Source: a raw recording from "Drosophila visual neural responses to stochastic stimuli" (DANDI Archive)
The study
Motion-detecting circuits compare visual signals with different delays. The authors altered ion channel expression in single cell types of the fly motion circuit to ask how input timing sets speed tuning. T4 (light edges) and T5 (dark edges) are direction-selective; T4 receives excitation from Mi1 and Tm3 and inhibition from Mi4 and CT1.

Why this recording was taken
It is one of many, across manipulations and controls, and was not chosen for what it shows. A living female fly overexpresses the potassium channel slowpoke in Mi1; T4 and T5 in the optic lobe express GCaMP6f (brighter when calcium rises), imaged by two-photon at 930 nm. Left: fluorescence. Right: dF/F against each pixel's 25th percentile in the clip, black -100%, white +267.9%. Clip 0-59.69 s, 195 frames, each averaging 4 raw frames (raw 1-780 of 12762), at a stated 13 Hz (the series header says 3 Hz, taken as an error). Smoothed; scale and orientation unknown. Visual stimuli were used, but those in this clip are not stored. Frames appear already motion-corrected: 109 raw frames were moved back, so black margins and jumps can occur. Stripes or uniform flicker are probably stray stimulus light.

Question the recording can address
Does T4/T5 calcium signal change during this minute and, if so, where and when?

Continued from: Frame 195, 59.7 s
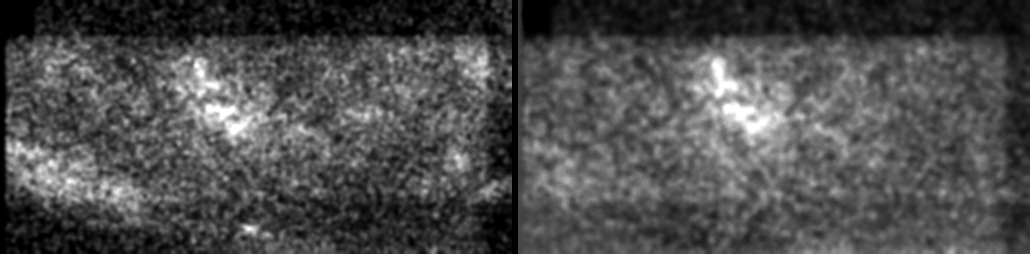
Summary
T4 and T5 neurons compare visual inputs with different delays and take up calcium when edges move their preferred way, which GCaMP6f reports. Slowpoke in Mi1 should alter the timing of one T4 input.

Five brief responses crossed the labelled neuropil, at about 11.1–12.9, 22.8–24.3, 32.9–34.5, 45.2–46.5 and from 59.1 s to the end. Each was a patch of processes whose position stepped along a diagonal path at a little over half the imaged height per second where it could be tracked best. The first, second and fifth ran from the lower boundary towards the opposite margin, the third and fourth the other way. Individual groups of processes brightened and faded mostly within 0.3 to 1 s. Between responses the tissue was quiet apart from an even floor that rose after the first and third responses and fell after the second and fourth, probably stray screen light. The oblique band and compact spots were standing features.

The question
Yes: T4/T5 calcium very probably changed, locally and in sequence: compare 11.1 with 12.3 s, 22.8 with 24.0 s, 32.9 with 34.2 s. Tissue displacement often accompanied the responses but does not explain them. The second, third and fourth began with no tissue missing; the band stayed in register through the third; and displacement at 13.2–13.5 and 21.2–21.5 s brought no strong patch. Two other slowpoke flies with few shifted images show patches moving in the same senses at nearly the same times, and a Tm3-driver control with none moved back also responds in bouts near these times, so a shared stimulus is likely. Exact brightness at 45.8–46.5 s is less sure, since displaced averages and some focus change may contribute. The stimulus itself is not stored, and T4 cannot be told from T5 in the image. The controls were not matched for imaging plane or driver, so slowpoke's effect on timing cannot be judged.

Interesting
1. The path shifts sideways when the direction reverses, lying further from the oblique band by roughly a quarter of the imaged height, and one other slowpoke fly shows a similar offset. This would fit neighbouring lobula plate layers with opposite preferred directions (PMC5582866). I am fairly confident of the offset, less so of the layers. Layer markers and edges of known direction would test it.

2. The floor alternates with the responses: it rises around the first and third and falls around the second and fourth. Bright and dark edges taking turns would do this, making T4 likely in the first, third and fifth and T5 in the second and fourth. The first two share nearly the same path, as T4 and T5 of one preferred direction should, since they end in the same layer. Confidence is moderate; the stimulus record or separate T4 and T5 labels would settle it.

3. Displacement clusters around responses in this fly. The bright moving patch may have misled the stored alignment in dim tissue, or the fly may have moved when it saw the edges. I cannot choose between these. Uncorrected frames, a calcium-insensitive red marker and behaviour records would separate them.

